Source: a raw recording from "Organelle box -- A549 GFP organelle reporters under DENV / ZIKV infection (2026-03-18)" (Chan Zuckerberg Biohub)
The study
Live A549 human lung adenocarcinoma cells, each well carrying one of six GFP-tagged organelle markers, were imaged in 3D every 6 h on a spinning-disk confocal in two uninfected wells, a Dengue-virus well and a Zika-virus well.

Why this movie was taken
It is one of 8 Zika fields (well D5) filmed with this marker, as part of a collection for comparing organelles and cell state across infection conditions; it was not chosen for what it shows. Left panel: GFP-tagged ATP1B3, a plasma membrane marker, as a maximum projection that may not span the full cell depth, reduced in size and shown at gamma 0.7 with fixed contrast; the brightest parts can saturate. Right panel: label-free phase of the same field, one plane. Scale 0.353 µm per pixel. Four frames, at 0, 6, 12 and 18 h after the first frame; virus was added a few hours before filming, at an unstated dose. No channel reports which cells are infected. Cells can move, divide or detach unseen between frames, and bleaching, drift and focus are uncorrected. Fields from one well may overlap and are not independent replicates.

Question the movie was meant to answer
Do the distribution or brightness of ATP1B3-GFP, and the shape, number or appearance of the cells, change over 18 h in a Zika-virus-infected well, and if so how?

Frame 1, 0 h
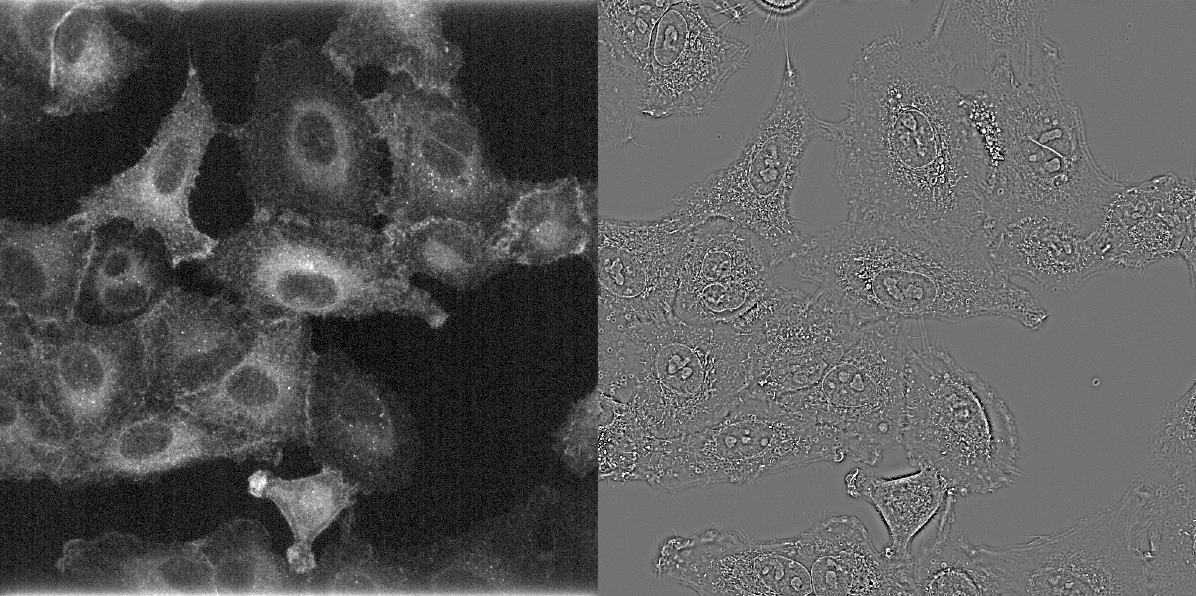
These A549 cells, an epithelial-like lung tumour line, carry GFP on ATP1B3, the β3 subunit of the Na,K-ATPase. From other work, β subunits pair with the catalytic α subunit in the ER, and only assembled pairs leave for the Golgi and plasma membrane (PMC8192048), where the pump exports three Na⁺ for two K⁺, sustaining ion gradients and cell volume. Zika virus remodels the ER to replicate and can cause vacuolation, rounding and death, so the marker could report altered trafficking, membrane shape or cell loss.

A few hours after virus was added, most cells are still spread and attached in a loose sheet with open gaps, and phase shows intact nuclei with distinct nucleoli. ATP1B3 marks ruffled edges and some cell contacts, but many cells also hold a perinuclear haze around darker nuclei, probably ER and Golgi pools, although the projection adds membrane lying above and below. Scattered puncta are probably endosomes or lysosomes. Brightness differs between neighbours, suggesting uneven expression or cell thickness.

Two cells stand out: a small, contracted triangular cell with bright, knobbed tips, and a weakly labelled cell with two round ATP1B3-poor areas. Phase shows an outlined nucleus with nucleoli in each area, so this cell is binucleate, as tumour lines often are, rather than vacuolated. Neither can be attributed to Zika, since nothing here identifies infected cells.

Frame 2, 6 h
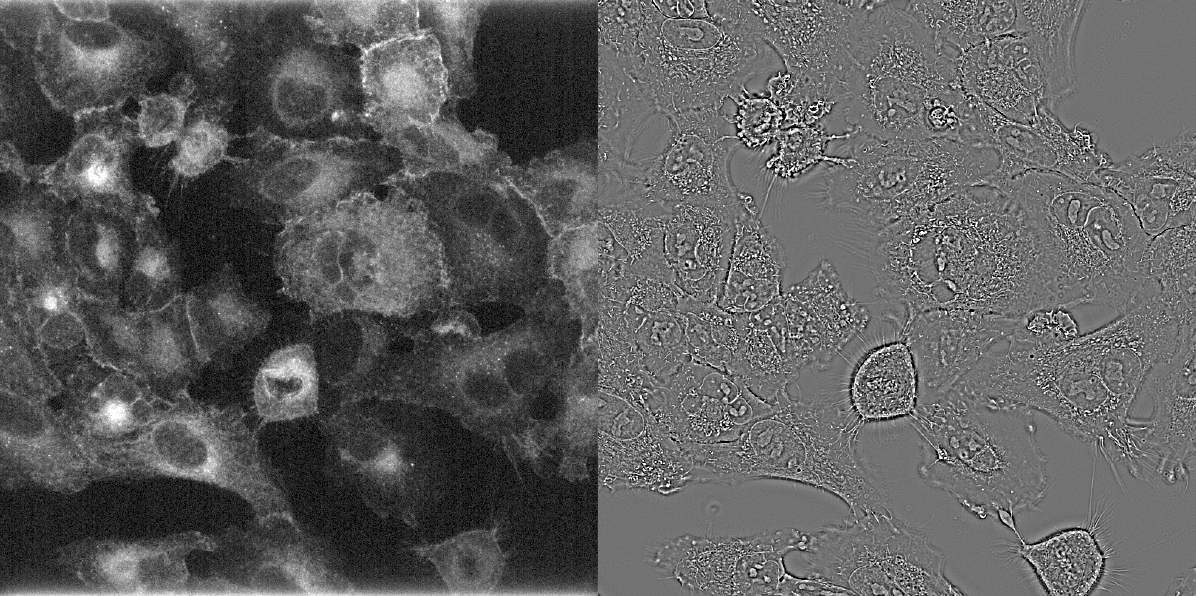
The sheet rearranges extensively: cells occupy much of the former central-right gap while other openings appear, so most individuals, including the small triangular cell, cannot be matched confidently across six hours. Migration is the likely cause, with some possible field drift.

Several cells now concentrate ATP1B3 in a compact patch beside the nucleus, where at 0 h it mostly formed a diffuse perinuclear haze. Three of the brightest cover about 40–70 µm² and stand four to five times above their surroundings. This may be pump subunit held in ER gathered near the nucleus or in the Golgi; in other cells Zika gathers ER into perinuclear clusters where it replicates (PMC10754076). Thicker cell centres in the projection could look similar. Contacts and ruffled edges remain labelled, so surface delivery has not obviously failed.

Two small, adjacent cells with fine processes have strongly blebbed margins and a smaller lump beside them. They may be daughters re-spreading after division, whose cortex often blebs, but early apoptosis would also bleb. Two other contracted cells trail retraction fibres; one has an elongated ATP1B3-poor centre, possibly condensed chromosomes in mitosis. Virus-induced contraction is the alternative. Most cells remain spread, without widespread loss.

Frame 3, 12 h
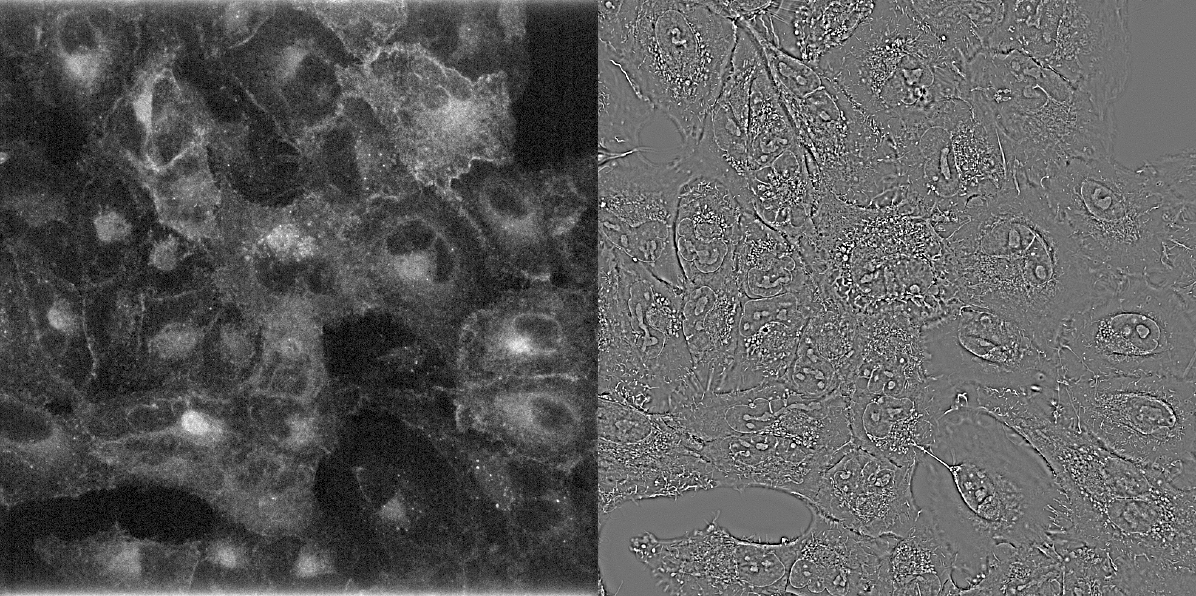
The sheet fills in rather than breaking down: spread cells now occupy the gap that ran through its centre-left, and no strongly contracted cells remain. A group of broader, contacting labelled cells lies near the former position of the two small blebbing cells, which would fit re-spreading after division, but several nuclei overlap there and the match is uncertain. The two retracted cells cannot be matched, but the absence of rounded remnants makes mitosis or reversible contraction more likely than death, although unseen detachment remains possible.

Compact juxtanuclear patches are now widespread, though mostly dimmer than the brightest at 6 h. Phase shows many lying over a granular zone, with the nucleus curved around it, and one fills the space between two nuclei, so the patches are organised cytoplasm rather than just thick cell centres. Uninfected wells at this time keep broad perinuclear haze instead. Gathered ER at a replication site would fit, but infection is unmarked.

The large granular cell with clustered nuclei, probably the same one displaced, has lost much of its broad ATP1B3 signal and clear ruffled margin. It now holds a cluster of ATP1B3 puncta beside the nuclei, perhaps endosomes, lysosomes or Golgi fragments. Contacts remain labelled. Phase shows nucleated, spread cells within some ATP1B3-dark areas, so these are weak expressers, not cell loss. No death or vacuolation is evident.

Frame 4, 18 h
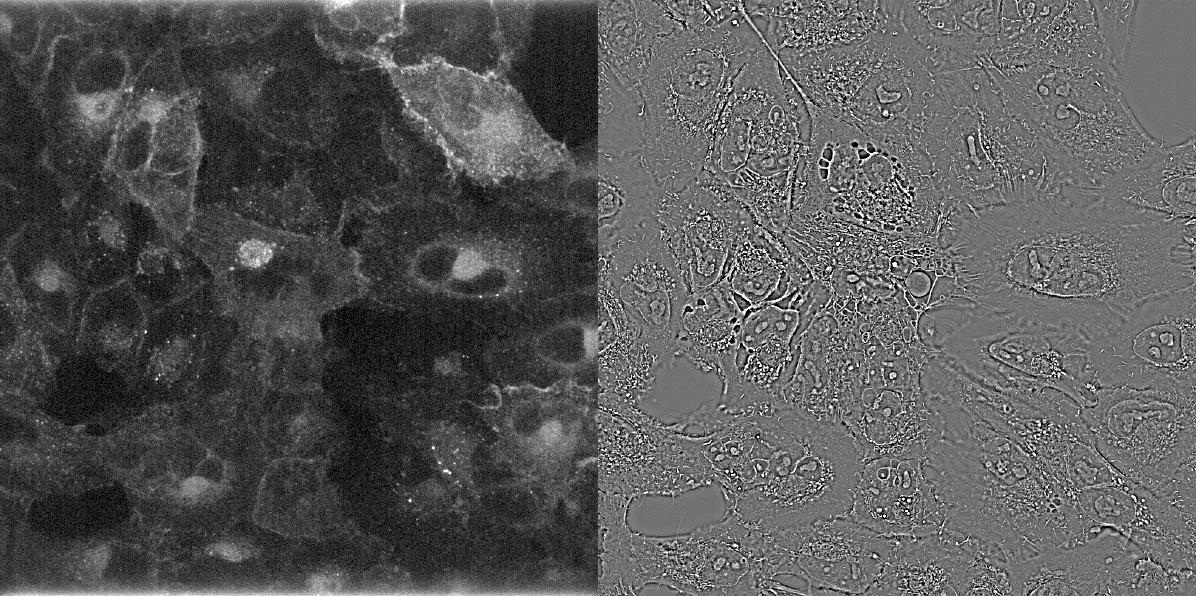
Some cells now become strongly vacuolated, the clearest change so far that could be cytopathic. In one upper-central cell, clear sharply outlined compartments, the larger about 3–5 µm across, line the nucleus and fill the cytoplasm; none was visible there at 12 h. The granular multinucleate cell's margin turns to foam around a smooth round body about 9 µm wide. Left of centre, one cell holds small round vacuoles, but the larger angular clear spaces lie where several cells meet and could be widened intercellular spaces. Zika infection is known to produce ER-derived vacuoles that can precede paraptosis-like death (PMC6971992); swollen endosomes or lysosomes and general stress are alternatives, and uninfected wells also contain occasional vacuolated cells. The upper cell's vacuoles lack obvious ATP1B3 rims, but its weak label makes this inconclusive about their origin.

Right of centre, the ATP1B3 patch between two nuclear profiles keeps its size, about 100 µm², but stands out more sharply, from three to nearly five times its surroundings, mostly because the rest of the cell dims. Virus-gathered ER or Golgi could fill this space. The granular multinucleate cell's puncta do tighten, from about 120 to 95 µm², into a rounder cluster.

Many contacts and cell bodies dim, the median cell signal falling by about a third since 12 h, yet the brightest upper cell keeps its ruffled label while elongating, so uniform bleaching alone is unlikely. Gaps open and shrink, but most cells remain spread without mass loss.

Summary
ATP1B3, the β3 subunit of the Na,K-ATPase, is known to help the pump mature in the ER and reach the plasma membrane. At 0 h, spread A549 cells carry it on ruffles and contacts and in perinuclear haze, probably biosynthetic pools; one is binucleate. By 6 h the sheet has rearranged, and several cells hold compact juxtanuclear patches, consistent with gathered ER or Golgi. Two small blebbing neighbours may be re-spreading daughters or early apoptotic cells; two others are contracted, through mitosis or stress.

By 12 h, spread cells fill much of the central-left opening, no strongly contracted cells remain, and patches are widespread, many over granular cytoplasm with the nucleus curved around it. A large granular multinucleate cell has probably lost much of its broad label and gathered puncta beside its nuclei. By 18 h that cluster is rounder, a patch between nuclear profiles in another cell stands out more against dimmer surroundings, and a few cells are vacuolated. Most cells remain attached. Migration makes many individuals untraceable, so some changes are differences between populations rather than histories of single cells.

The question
Yes, partly. ATP1B3 shifts from mainly diffuse perinuclear haze at 0 h towards compact juxtanuclear patches from 6 h, and the median signal over cell-covered area falls by about 40% from 0 to 18 h, mostly after 12 h. A second field of the Zika well shows compact patches too and a similar fall (about 45%). Three fields from two uninfected wells change by only −13% to +14%, and the uninfected cells examined at 12 h keep broad haze, so a shared bleaching schedule is an unlikely main cause; flattening, focus, crowding or cell exchange could still contribute, and one bright cell keeps its surface label. Cell-covered area rises from about 72% to 94%, without mass loss, and uninfected fields fill in as well. A few cells vacuolate at 18 h, but occasional vacuolated cells occur in uninfected wells too. The comparison favours an infection effect on ATP1B3. It does not prove one: infected cells are unmarked, only one Zika well was filmed, and its fields are not independent; a Dengue field dims by about 28%.

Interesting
1. The juxtanuclear ATP1B3 patches (6–18 h), including one between nuclear profiles, could be virus-gathered ER. Their 40–120 µm² overlaps the 50–300 µm² reported for Zika's main ER replication compartments (PMC10754076), and in an astrocytoma line Zika disperses the Golgi around such a compartment (PMC13517270), which argues somewhat against a simply compacted Golgi. The patches are clear, their identity is not. Staining for Zika envelope or NS proteins, dsRNA, calnexin and GM130, compared with uninfected cells, would distinguish these.

2. The vacuoles at 18 h lack obvious ATP1B3 rims in the upper-central cell, which might favour ER over plasma-membrane-derived vesicles. Confidence is high that vacuoles appear, low about their origin because the label is weak, and some angular clear spaces left of centre may lie between cells. Brighter ATP1B3 imaging with ER and LAMP1 markers, dextran uptake and viral staining would test this.

3. The granular multinucleate cell apparently exchanges broad ATP1B3 label for a tightening juxtanuclear cluster (6–18 h). Internalised pump, lysosomal delivery or Golgi retention could explain this; confidence is moderate because its identity across frames is only probable. Frequent imaging, surface-antibody pulse-chase, and LAMP1 and Golgi markers could separate these routes, and tracking would show whether fusion or failed division made it multinucleate.

